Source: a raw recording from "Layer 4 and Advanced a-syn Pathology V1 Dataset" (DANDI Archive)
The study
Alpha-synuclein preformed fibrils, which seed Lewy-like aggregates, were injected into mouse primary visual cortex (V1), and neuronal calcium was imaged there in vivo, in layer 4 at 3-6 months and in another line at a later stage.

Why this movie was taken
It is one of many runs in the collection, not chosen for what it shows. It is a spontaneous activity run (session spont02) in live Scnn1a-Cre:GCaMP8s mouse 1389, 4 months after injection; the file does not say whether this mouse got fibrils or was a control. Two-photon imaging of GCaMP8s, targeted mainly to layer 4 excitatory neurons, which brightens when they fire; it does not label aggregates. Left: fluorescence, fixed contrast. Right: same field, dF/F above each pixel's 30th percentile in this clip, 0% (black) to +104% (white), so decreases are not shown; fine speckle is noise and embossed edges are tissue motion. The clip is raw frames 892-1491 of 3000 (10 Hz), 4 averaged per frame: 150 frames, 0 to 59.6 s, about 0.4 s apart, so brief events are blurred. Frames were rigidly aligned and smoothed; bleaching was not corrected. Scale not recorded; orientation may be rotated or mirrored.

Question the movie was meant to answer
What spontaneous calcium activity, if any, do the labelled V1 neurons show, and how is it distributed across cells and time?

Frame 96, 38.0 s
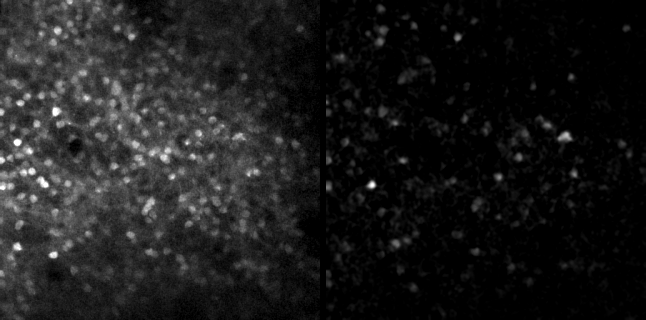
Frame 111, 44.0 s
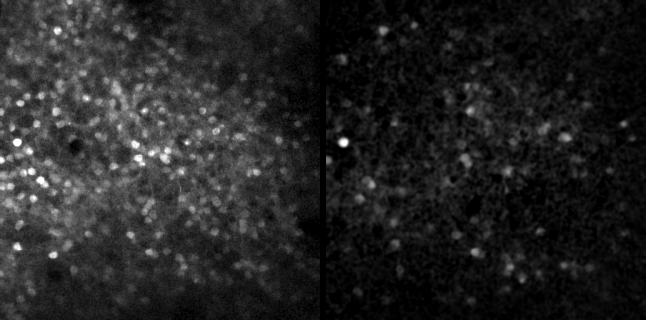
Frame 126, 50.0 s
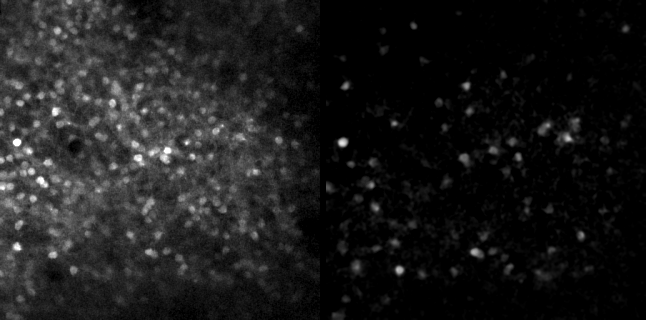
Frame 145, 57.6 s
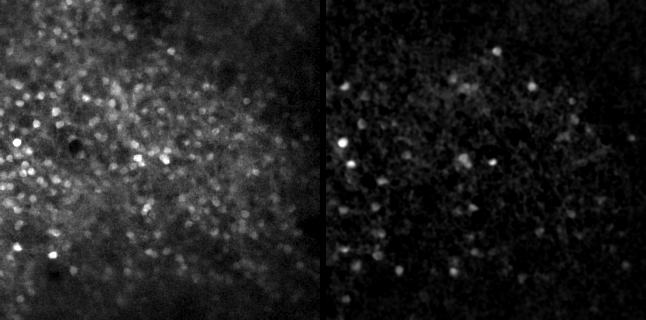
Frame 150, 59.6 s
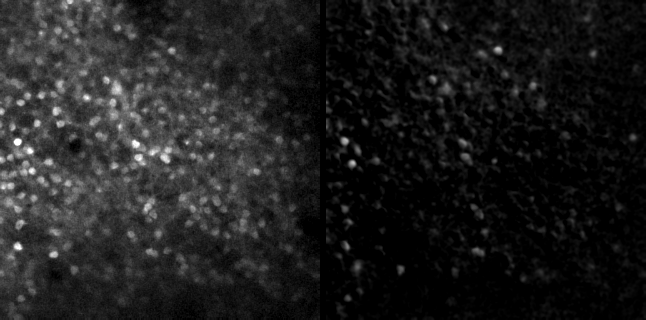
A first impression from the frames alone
One layer 4 neuron holds calcium high for about 21 s, far longer than typical events. Seen: the soma has little dF/F at 38.0 s, switches on at 38.4 s and stays near or above the display ceiling for most of the clip. It dips at 50.4-51.6 s, recovers by 52.4 s and declines from 58 s. Typical longest events last about 3 s and other plateaus 7-10 s. Known: GCaMP8s decays within about a second or less, so calcium must keep entering or clear abnormally slowly. Inference: persistent spiking is most likely, because the cell can dip and recover quickly. Slow clearance, a stressed cell or an up-shifted excitability state remain possible. The treatment group is unknown, so no link to alpha-synuclein can be made.

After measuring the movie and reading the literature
One visual-cortex neuron stays active for 21 seconds
One nerve cell in a mouse's visual cortex kept a high calcium signal for at least 21 seconds, the longest of 693 active spots checked, and it probably kept firing on and off, though no electrical recording exists to prove that.

What could not be tested comes first. There is no electrical recording, no unclipped trace, no treatment label, and no second view of this cell. Everything about cause is inference from 1 event in 1 cell.

The event is real. A bright cell body at the left of the field is near baseline until 36.0 s, takes a small step at 36.4 s and a large one at 38.4 s, and stays above 50% dF/F until about the clip end, 21.2-21.6 s depending on window size. The end is cut off. The rise is confined to the soma, the tissue did not shift appreciably, and 35 neighbouring spots changed by a median of 3%. Averaging four frames could hide brief gaps but could not create the plateau.

Its flatness is partly display clipping. At its unsaturated rim the signal fluctuates, with estimated peaks near 160% and a mean near 106%.

Is it exceptional? It is the longest of 693 active spots in six clips. Among the 392 spots in the four spontaneous clips the next is 12.4-13.2 s; the 17-18 s runs are all from clips with gratings. A tail fitted to the other spontaneous spots predicts only about 0.005-0.02 runs this long, a comparison made after the cell was picked. Against that, measured at half its own peak its longest stretch is 12.0 s, no longer than a cell in another clip of this mouse. All five other clips have runs above 13 s if short gaps are bridged. So it is an extreme, but how extreme depends on the threshold.

What keeps calcium up? The sensor's half-decay is about 0.2 s in mouse brain. This cell's earlier small events fell by more than half within 0.8 s, and during the plateau it dipped and regained the ceiling within 0.8 s. Calcium most likely kept entering, through sustained or repeated firing, though depolarisation without spikes can also raise calcium. One measurement pulls the other way: the final decline has a half-time of 2.3-2.6 s, and the cell has about the brightest baseline in the field. Slower clearance at high load may lengthen the episode.

The first step coincided with a small population rise, and the plateau's ripples follow the population (r = 0.48). Over the whole clip the correlation is -0.12, and the population was quieter during the plateau than before. Shared state may have triggered or modulated the episode but did not visibly sustain it.

There is no source paper. The nearest work opened shows firing that waxes and wanes over tens of seconds in isolated cortex; fibril-seeded mice showed unchanged calcium decay. What is left is one in vivo instance, of modest interest until the full recordings are examined.

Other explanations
1. Slow calcium clearance or indicator buffering as the main cause, about 12%. For: brightest baseline in the field (rank 1 of 549 local peaks) and a 2.3-2.6 s final decline. Against: small earlier events clear fast, and dips and re-rises need new entry. Clearance at high load is untested.

2. Stressed cell or up-shifted excitability state, about 10%. For: bright baseline, abrupt onset, outlier duration among spontaneous spots. Against: it is falling at the clip end and had ordinary small events earlier. Fibril treatment is unknown.

3. Shared brain state as trigger or modulator, a contributor, about 25% (not exclusive). For: the first step at 36.4 s falls in a small population rise (0.08 to 0.20); within the plateau target and population correlate at 0.48, above all 49 circular shifts, but the window is short. Against: whole-clip correlation is -0.12 (circular-shift p about 0.8), population mean was lower during the plateau than before it (0.114 against 0.142), and 45 other spots correlate below -0.3 while 12 exceed 0.6. The best partner, 0.78, is within chance (11% of shifts match it).

4. Motion, focus, baseline or display artefact as the whole event, under 4%. Clipping flattens the top, but the unsaturated rim rises too and nothing else steps at onset.

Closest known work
NEAREST OPENED: PMC5766587 (passages): firing in isolated mouse somatosensory cortex fluctuates from milliseconds to tens of seconds. Same: slow, spontaneous changes in firing. Different: slices, electrodes, ensembles. Left as new: one instance of a 21 s single-cell calcium episode in V1 in vivo.

PMC8643497 (opened, passages): in vivo calcium imaging after fibril seeding; transient amplitude rose, decay unchanged. It cites slower decay in an alpha-synuclein overexpressing line (not opened). Different: striatal injection, GCaMP6, isolated transients. It argues against slow clearance as a default in fibril-seeded mice.

PMC10060165 (opened, passages): jGCaMP8s half-decay about 200 ms in mouse brain. It sets the sensor limit; no such plateau seen in the passages read.

PMC11452489 (opened, passages): plateau depolarisations drive large calcium transients in cultured neurons, with or without spikes. Different: hundreds of milliseconds, in culture.

No printed case of a roughly 20 s episode in single V1 layer 4 neurons was found; only titles and abstracts were searched.

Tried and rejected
Finding the same cell in other mouse-1389 clips: no field match (0.12 against 0.97 for a control). Motion or a field-wide step at onset: none large enough. Reading amplitude from the clipped core: replaced by an unsaturated rim. Bleed-through from a neighbour: the rise is centred on the soma and falls off beyond about 6 px. Calling the event simply the end of a smooth tail: withdrawn for fixed-threshold duration, because the spontaneous tail predicts only 0.005-0.02 such runs. Population-driven plateau: whole-clip correlation is -0.12. Link to alpha-synuclein: no treatment labels.

COULD PROCESSING PRODUCE IT? Averaging 4 frames cannot create 21 s, but could hide gaps of under about 0.4 s. Clipping makes the top look flat. The 60 s excerpt cuts off the end and comes from a 300 s run, so true length and recurrence are unknown. The 30th-percentile baseline lies in the quiet part before onset (96 of 150 frames), so it does not create the rise, but it would hide cells that are on for most of a clip.

